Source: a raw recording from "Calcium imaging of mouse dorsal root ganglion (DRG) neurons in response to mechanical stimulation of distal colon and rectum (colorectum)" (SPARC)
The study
The authors image whole DRGs kept ex vivo (32–34°C Krebs solution) and still connected to the colorectum, to characterize how colorectal sensory neurons respond to mechanical and chemical stimuli and where they lie. VGLUT2 sensory neurons express the calcium indicator GCaMP6f (brighter when calcium rises).

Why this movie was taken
It is one of many recordings across ganglia, mice and stimuli. Here: L1 DRG, male, 17.2 weeks, saline group; the stimulus, read from the file name, is mucosal shear (fluid flow along the colorectal lining; 20–30 ml/min in the record). Onset times are not recorded. Only a small share of a ganglion's neurons serve the colon. Widefield; 175 frames, 0 to about 35 s (timed from this mouse's other recordings), one in 12 of 2100 kept, so brief events can be missed. Scale unknown. Top: fluorescence, reduced in size. Bottom: same field, aligned, each spot's rise over baseline relative to its surroundings (black none, white 4%), lightly smoothed; it hides field-wide changes, and movement, focus shifts or debris can light it up. Rings or crescents appearing when tissue shifts are probably dust. It may be uneventful.

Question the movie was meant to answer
Do any neurons in this ganglion change their calcium signal during the recording, and if so, where, when and for how long?

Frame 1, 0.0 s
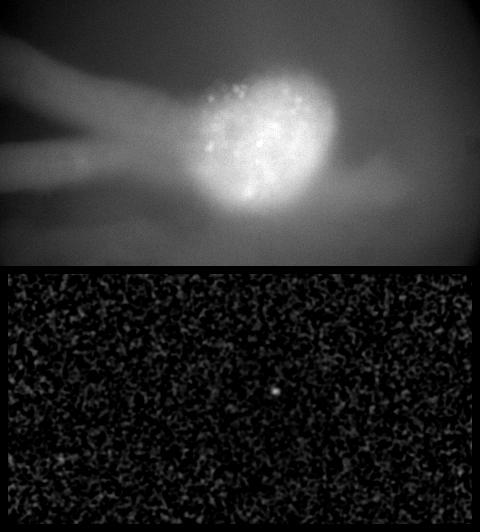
This L1 ganglion holds the cell bodies of sensory neurons, each sending one axon branch to the periphery and one to the spinal cord. The bright oval is the packed soma region, and the dimmer trunks joining it are probably nerve, root or both; the frame cannot say which. In colorectal afferents, shear along the mucosa is thought to open mechanically gated channels at the endings, directly or through signals from the epithelium. Spikes then travel to the ganglion, where invasion of the soma opens voltage-gated calcium channels and GCaMP6f brightens. The experiment asks which VGLUT2 neurons do this during flow; few are expected, since most neurons here serve other targets.

At the start the ganglion is almost entirely quiet. The individually visible somata, including the cluster along one margin, are bright through resting calcium, indicator level or depth, not necessarily activity, and show no rise over baseline. The exception is one soma-sized spot near the ganglion's centre, already above baseline. It is probably a neuron with raised calcium, perhaps firing spontaneously or caught late in a transient. With stimulus onset unknown, I cannot tie it to shear; a decay in later frames while its neighbours stay still would support a real transient.

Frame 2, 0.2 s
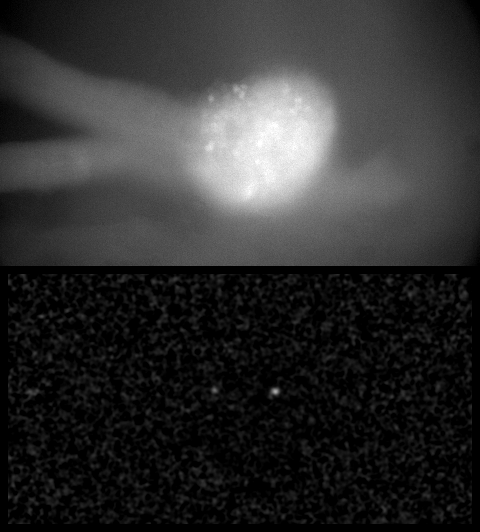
The neuron near the ganglion's centre still has raised calcium. Its signal is at least as strong as before, which argues against a one-frame flicker and gives no sign yet of the decay I was looking for. GCaMP6f reports calcium after buffering, and somatic calcium clears slowly through pumps and mitochondrial uptake, so 0.2 s is too short to separate continued firing from the top of a single transient.

A second soma-sized spot has just become visible at the edge of the soma region facing the paired trunks. This could be a neuron beginning to respond as spikes reach its cell body. However, it is faint, and a similarly weak patch has appeared far out along a trunk, away from the soma region, so I treat it as a candidate until it grows or persists. Several somata also look slightly crisper, so a small focus change could contribute. The other visible somata, including the marginal cluster, remain at baseline.

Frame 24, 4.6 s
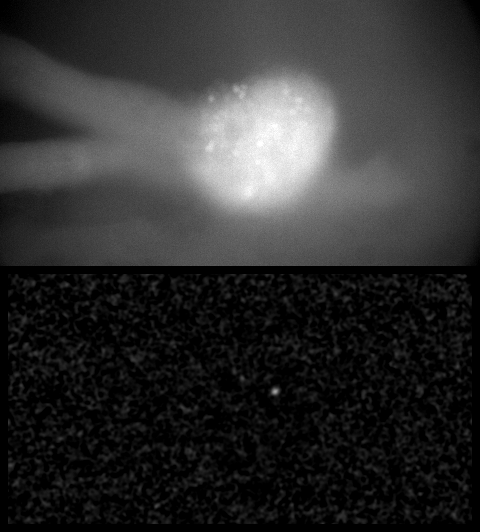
The candidate neuron at the edge facing the trunks went through a brief calcium transient. Its signal grew from faint at 0.2 s to a peak near 1.0 to 1.2 s, fell by about half by 2.4 s and was back at its starting level between about 3.4 and 4 s. A quick rise with a slower fall fits a spike or short burst invading the soma, then calcium clearance by buffers and pumps. In this kind of preparation GCaMP6f usually recovers within 1 to 2 s of a spike [PMC6513768], so a fall over 2 to 3 s suggests several spikes. The neuron near the centre stayed up meanwhile, so a shared focus shift is unlikely. The weak patch on the trunk did not persist and was probably noise.

The central neuron is still elevated at 4.6 s with no clear decay. That is long for one GCaMP6f transient, so repeated firing is more likely, although slow calcium clearance or a baseline offset could look similar.

Two weaker rises, each about 1%, also appear. One lies between the two neurons, builds from about 2.8 s, peaks near 3.4 s and is still present at 4.6 s. The other lies close to the central neuron, toward the trunks, and lasts from about 3.8 to 4.4 s. Both are soma-sized and may be small responses to one or a few spikes, but they are not far above the flicker. Without an onset time none of these cells can be tied to shear.

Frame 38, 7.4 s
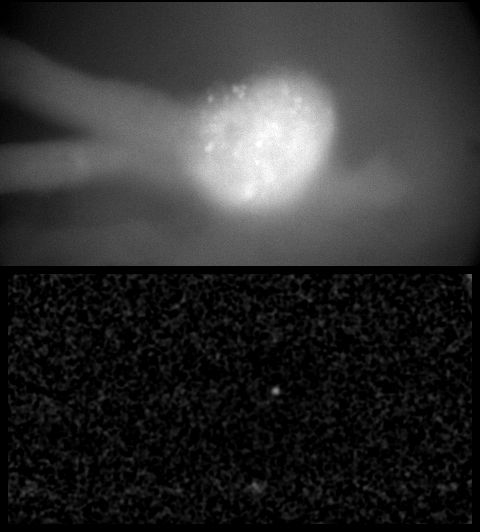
The central neuron is still holding its calcium above baseline at 7.4 s, perhaps slightly lower than at 4.6 s but without a clear return. Over 7 s of sustained signal is hard to explain by one spike or short burst, whose GCaMP6f signal usually fades within a second or two. Ongoing firing that keeps reopening somatic calcium channels is the likelier cause. Slow clearance, or a baseline taken when this cell was dimmer, remains possible.

No other neuron convincingly joins it. The weak rise between the two neurons fades into the flicker by about 5.2 s. It lasted some 2 s and fell gradually, which suits a small transient better than noise, but at about 1% it stays uncertain. The neuron facing the trunks has not clearly fired again. The ragged patch at 7.4 s lies just outside the soma region and appears as the tissue shifts slightly, so movement or dust explains it better than calcium entry. Sustained activity is therefore confined to one cell, with no recruitment that would suggest a shear response.

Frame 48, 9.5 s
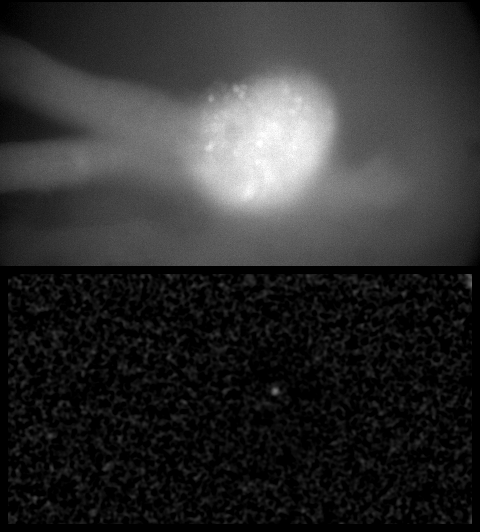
The central neuron is still above baseline at 9.5 s, but its signal is a little weaker than at 7.4 s, without any new upstroke in between. If this slow fall is real, calcium entry through somatic channels is no longer quite keeping up with removal by pumps and mitochondria. Firing may be slowing, or the cell may be in the long tail of a burst that began before the recording. The drop is small and close to the noise of the signal, so a return to baseline is still needed to choose between these and a fixed baseline offset.

No other neuron joins it. The neuron facing the trunks stays silent. The patch just outside the soma region fades after 7.8 s, and a faint crescent beside the central neuron, on the side toward the trunks, is strongest at 7.6 to 7.8 s. Both came with the tissue shift, so they are probably dust edges rather than calcium entry. If shear flow is already on, it is not recruiting additional visible somata over these 2 s.

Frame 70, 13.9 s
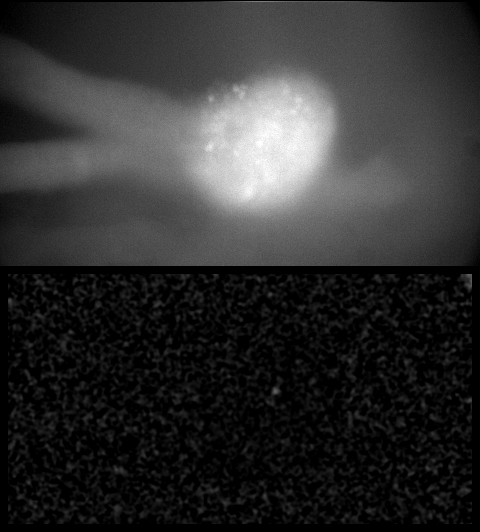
The central neuron is slowly losing its raised calcium, but most of the rise is still there. After a slight rebound between 10 and 11 s, too small to call new firing, its signal declines to 13.9 s, when well over half of the opening rise remains clear of the background flicker. Because the fall has continued, a fixed baseline offset is less likely. Removal by pumps and exchangers now probably outpaces entry, as firing slows or stops.

A fall lasting several seconds is too slow to be GCaMP6f's own decay. In isolated sensory neurons, a shoulder or plateau during recovery marks calcium that mitochondria took up and then released [PMC3481352], and that may be stretching out the recovery here. The earlier preference for ongoing firing should therefore be softened: the tail of a burst from before the recording fits about as well. The other bright somata keep their brightness over the same seconds, so focus drift or bleaching explains little of the drop.

No other neuron rises clearly, and the one facing the trunks stays silent, so there is still no visible recruitment by shear.

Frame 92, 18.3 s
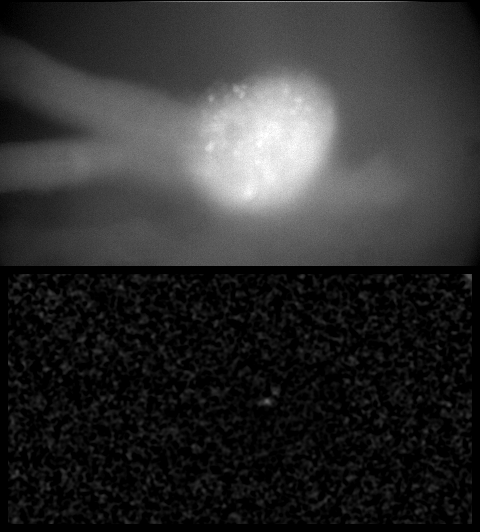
The central neuron keeps clearing its extra calcium, but it has not finished. Its signal drops fastest between about 14.5 and 16 s and then holds at roughly a third to a half of the opening rise until 18.3 s, with no clear upstroke. This fits firing that has slowed or stopped while pumps, exchangers and mitochondria continue the recovery. The start of the event, and so its cause, still lies before the recording.

Meanwhile the neuron facing the trunks becomes active a second time. Its signal climbs from about 15.3 s, stays up through 16 to 17 s and is falling by 18.3 s. The rise is about 1%, a third of its first transient, and spread over some 3 s, so a few spaced spikes are likelier than one burst.

A further spot appears right beside the central neuron, on the side toward the trunks, from about 17.9 s, and strengthens to 18.3 s while the central cell's remnant stays in place. Two separate positions suggest a neighbouring soma starting its own calcium rise, probably from spikes invading it, rather than the central neuron firing again. A dust edge crossed this spot when the tissue shifted at 7.4 s, but no shift accompanies it now. The marginal cluster stays quiet, and with no stimulus time recruitment by shear is unproven.

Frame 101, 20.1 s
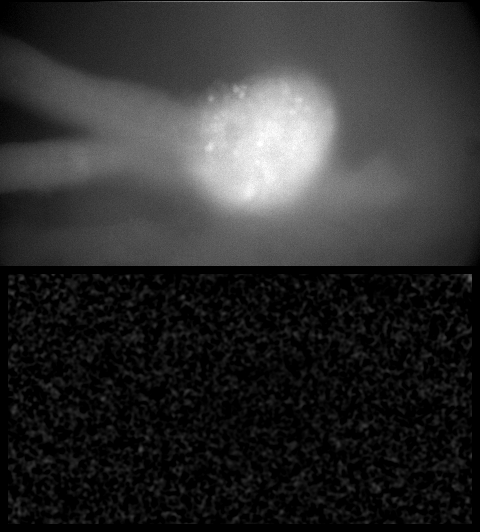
The neuron beside the central one has completed a brief calcium transient. Its spot stayed at one position, was strongest near 18.5 s, weakened from 18.9 s and was lost by about 19.7 s. A smooth decay makes noise less likely. A rise held for about a second and a fall of similar length fit a short burst or a few spikes opening somatic calcium channels, followed by buffering and extrusion. The visible somata did not shift with it, which argues against movement.

The second rise of the neuron facing the trunks has faded as well. The central neuron's remnant has sunk close to the flicker, but its brightness relative to its surroundings is still falling, so its recovery may not be complete. By 20.1 s no soma stands clearly above the flicker. Brief events at separate times in separate cells look more like sporadic firing than sustained recruitment by shear, though brief responses to flow remain possible.

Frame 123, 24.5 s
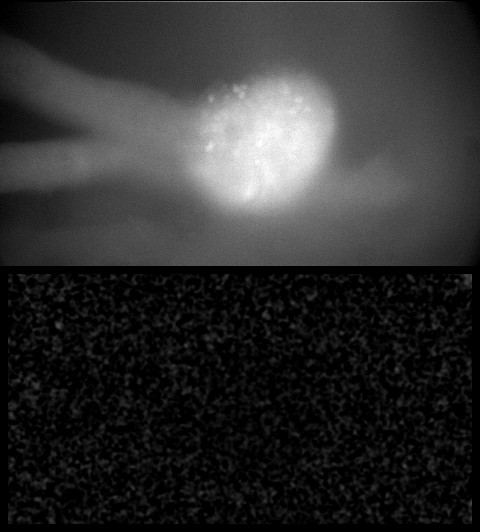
The ganglion is nearly quiet from 20.1 to 24.5 s, apart from one weak rise close to the central neuron. A soma-sized spot there brightens by about 1% at 22.5 to 23.1 s and fades within a second. It lies where a similar weak rise occurred near 4 s, clearly apart from both the central neuron and its neighbour. One soma responding twice to a spike or two is therefore likelier than noise, although each event alone is marginal.

The central neuron does not restart. Its brightness relative to its surroundings goes on falling slowly, so calcium removal is still finishing rather than already complete. Its neighbour and the neuron facing the trunks do not fire visibly again, so neither looks like the start of a repeating train. A single spike that raised somatic calcium only slightly could still be lost in the flicker or fall between frames. The faint speck at 24.5 s lies over the upper trunk, away from the somata, and is probably noise.

If flow is on during these 4 s, it is not driving sustained firing strong enough to see in these somata. This fits the small share of neurons that serve the colon, but it cannot exclude responses in deeper cells or flow that has not yet begun.

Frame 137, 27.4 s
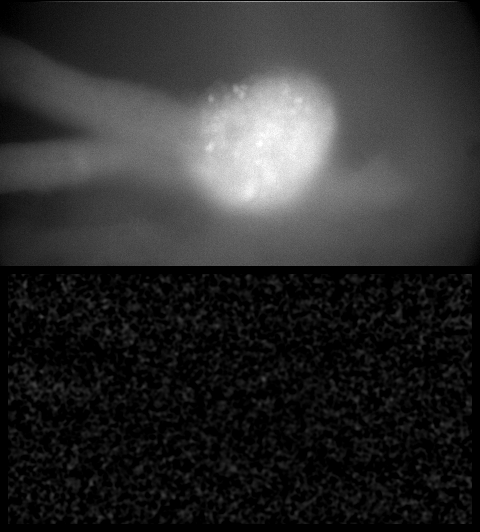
A weak calcium rise returns in the soma that brightened near 22.7 s, close to the central neuron on the side toward the trunks. It is up by about 1% at 26.2 to 26.4 s, fades by 26.8 s and is faintly visible again at 27.4 s. Small rises recurring at one fixed position are better explained by occasional spikes invading that cell body than by noise, although each is near the limit of detection.

The central neuron makes no new upstroke and continues its slow decline toward rest. Its neighbour and the neuron facing the trunks remain quiet, and no group of somata rises together. The speck over the upper trunk did not persist in place and was probably noise.

Either flow is not on, or it is not driving strong firing in these somata. The near silence alone cannot separate the two.

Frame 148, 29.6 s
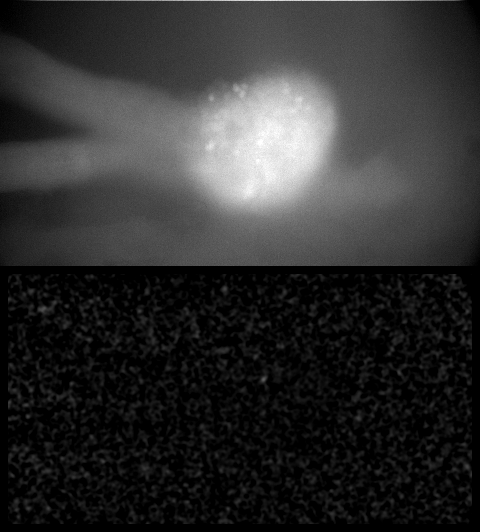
The neuron that had given weak rises near the centre now fires strongly. Its calcium signal rises to a first peak at 27.6 to 27.8 s, dips at 28.2 s, climbs to a higher peak of about 4 to 5% around 29.0 s, and is fading at 29.6 s. Two rises about 1 s apart suggest two short bursts or groups of spikes, the second reopening somatic calcium channels before pumps and buffers had cleared the first load. The quick recovery resembles the other brief transients, not the central cell's long event.

This is a separate soma: it lies about three soma widths from the central neuron and about four from the neighbour that fired at 18.5 s. Its position matches the weak rises near 4, 22.7 and 26.3 s, so one cell has probably gone from isolated spikes to a bout.

The other somata, including the marginal cluster, show no matching rise, which argues against movement. A weak patch over the upper trunk is probably noise or dust. Building activity in one cell fits irregular spontaneous firing, though a brief shear response remains possible. In other work mucosal afferents are silent at rest and answer light stroking with a brief burst [PMC6288476].

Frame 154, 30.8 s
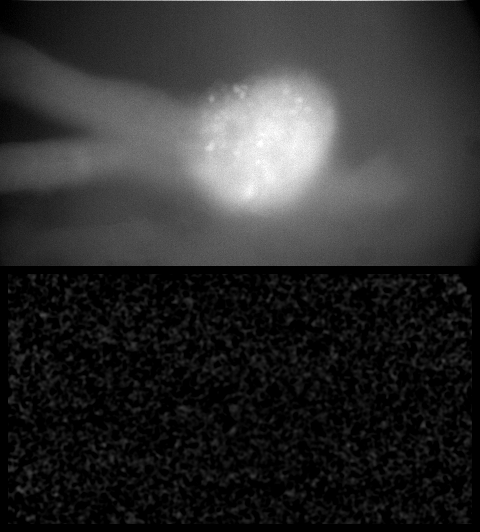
The neuron near the ganglion's centre has finished clearing its calcium. Its remnant is still just visible at 29.8 s, is lost in the flicker from 30.0 s, and does not rise again by 30.8 s. Recovery about 1 s after the 28.8 s peak fits a small calcium load from one or a few spikes, removed by buffers and pumps. The central cell's earlier event, which took many seconds to fade, implies a larger or longer load, such as a long spike train. The pair of rises therefore looks like a short bout, not the start of sustained firing.

No other soma stands above baseline, and the patch over the upper trunk did not persist, so it was probably noise. If flow is on, it is not holding any visible neuron in strong, continuous firing. A brief, rapidly adapting response to shear would look much like this bout, so without an onset time spontaneous firing and shear cannot be separated.

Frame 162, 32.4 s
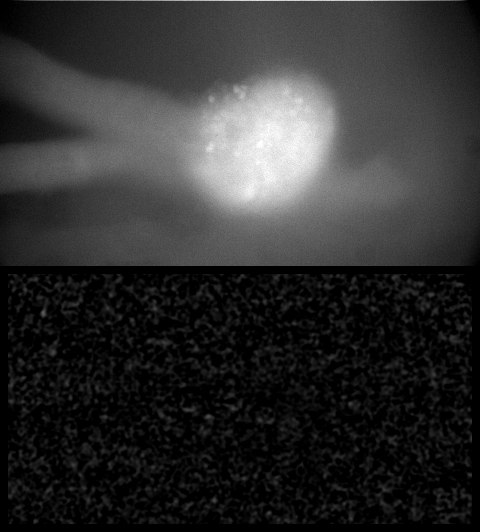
The ganglion stays quiet from 30.8 to 32.4 s, with no soma raising its calcium clearly above the flicker. The neuron near the centre does not fire visibly again after its pair of rises. About 2.5 s have now passed since it returned to baseline, which supports a short bout that ended rather than the first spikes of a sustained train.

Very faint streaks come and go near the bright somata at the edge facing the trunks, at 31.4 s and again from 32.2 s. They are flattened, barely exceed the flicker and accompany a slight softening of the somata, so a small tissue or focus shift explains them better than calcium entry. A weak soma response there is not excluded. The speck over the upper trunk at 32.2 and 32.4 s lies away from the somata and is probably noise or dust.

If flow is on, it is still not recruiting a visible group of neurons.

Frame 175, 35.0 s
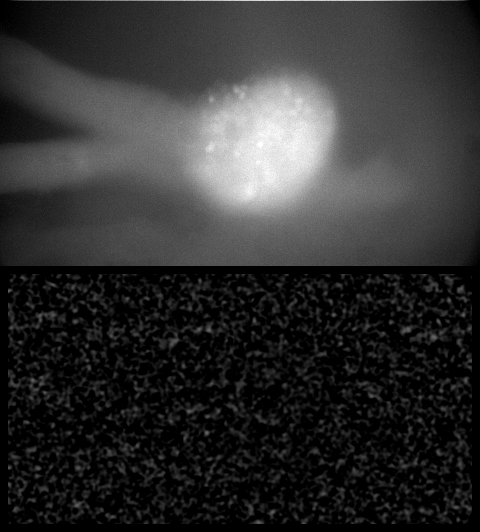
The ganglion ends the recording quiet, with no soma showing a new calcium rise from 32.4 to 35.0 s. Weak flecks near the centre and at the edge facing the trunks around 33.8 to 34.2 s are curved, do not build or decay like a transient and come with a small tissue shift, so they are probably dust edges. The stronger flicker at 35.0 s covers areas without somata too, so it is noise rather than calcium entry. The central neuron has levelled off, so its slow recovery is now essentially complete.

Over the whole movie, activity stayed sparse. One central neuron held raised calcium from before the recording and lost it over about 30 s, with about a third of the excess still present at 20 s. The neuron facing the trunks fired at the start and again, more weakly, at about 15 to 18 s. The central cell's neighbour had one transient at about 18 to 19.7 s. A fourth soma near the centre gave weak rises near 4, 22.7 and 26.3 s before its bout at 27.6 to 29.8 s. Spikes probably opened somatic calcium channels in each, but with no synchronous recruitment and no onset time, none can be assigned to shear; spontaneous firing fits equally well.

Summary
An L1 sensory neuron carries spikes from its peripheral ending past a cell body in the ganglion. When spikes invade the soma, voltage-gated calcium channels open and GCaMP6f brightens; buffers, pumps and mitochondria then restore resting calcium. Shear along the colonic mucosa could start such spikes, but only in the few neurons serving the colon. In mouse splanchnic nerves, the route to thoracolumbar ganglia, purely mucosal afferents are rare, about 4% of mechanosensitive fibres [PMC6288476].

The ganglion was mostly quiet. One central neuron already had raised calcium at 0 s, held it past 7.4 s, fell by half by about 17 s, kept about a third at 20 s and reached a steady level only near 30 s. The other bright somata did not fade with it. A neuron at the edge facing the trunks had a transient from the start to about 3.4 to 4 s, peaking near 1.0 to 1.2 s, and a weaker one at about 15.3 to 18.5 s. A soma beside the central neuron was up from about 17.9 to 19.7 s. A fourth soma, near the centre, gave weak rises near 4, 22.7 and 26.3 s, then a strong double rise at 27.6 to 29.8 s, peaking at 29.0 s. Nothing convincing followed. The marginal cluster, bright at rest, never clearly rose.

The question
Partly answered. Yes, four neurons probably changed their calcium: the central one (0 s to roughly 30 s, onset unseen), one facing the trunks (0 to 4 s and 15 to 18.5 s), the central neuron's neighbour (17.9 to 19.7 s) and a separate soma near the centre (27.6 to 29.8 s, with weaker rises before). A weak rise between the central neuron and the one facing the trunks, at about 3 to 5 s, may be a fifth. Without stimulus times, none can be assigned to shear.

In another recording of the same field, probably during distension, the same central neuron sat at rest, stepped up at about 27 to 29 s and was still high at the end. Its resting level there matches the level it reaches here near 30 s. Its long event is therefore not specific to shear, and may be left over from an earlier stimulus if that recording came shortly before; the gap is unknown. Weak, deep or very brief responses could be missed.

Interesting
1. The central neuron recovered over about 30 s, whereas GCaMP6f in such somata usually returns within 1 to 2 s of a spike [PMC6513768]. This could mean slowly declining firing, or a large load that mitochondria release gradually. I am confident of the slow fall, less of its cause. Another soma in the distension recording also recovered over more than 10 s, so slow events are not unique to this cell. Soma electrophysiology, then blocking mitochondrial uptake, would test this.

2. The fourth soma went from weak single rises to a bout. This could be irregular spontaneous firing or a response that built up as flow began. I favour spontaneous firing only slightly. Recording with flow off, with logged onset times, or with the nerve cut would show whether peripheral input drives it, and all 2100 frames would show whether the weak rises are single spikes.

3. Three of the four active somata lie close together. This could reflect shared targets, coupling through satellite glia, or chance. I hold this weakly, because the events did not start together, and dye coupling between neurons and satellite glia was absent in 3-month-old mice, appearing only from 8 months [PMC9916822]; this mouse was about 4 months old. Colonic retrograde tracing, repeated trials and gap-junction block would separate these.

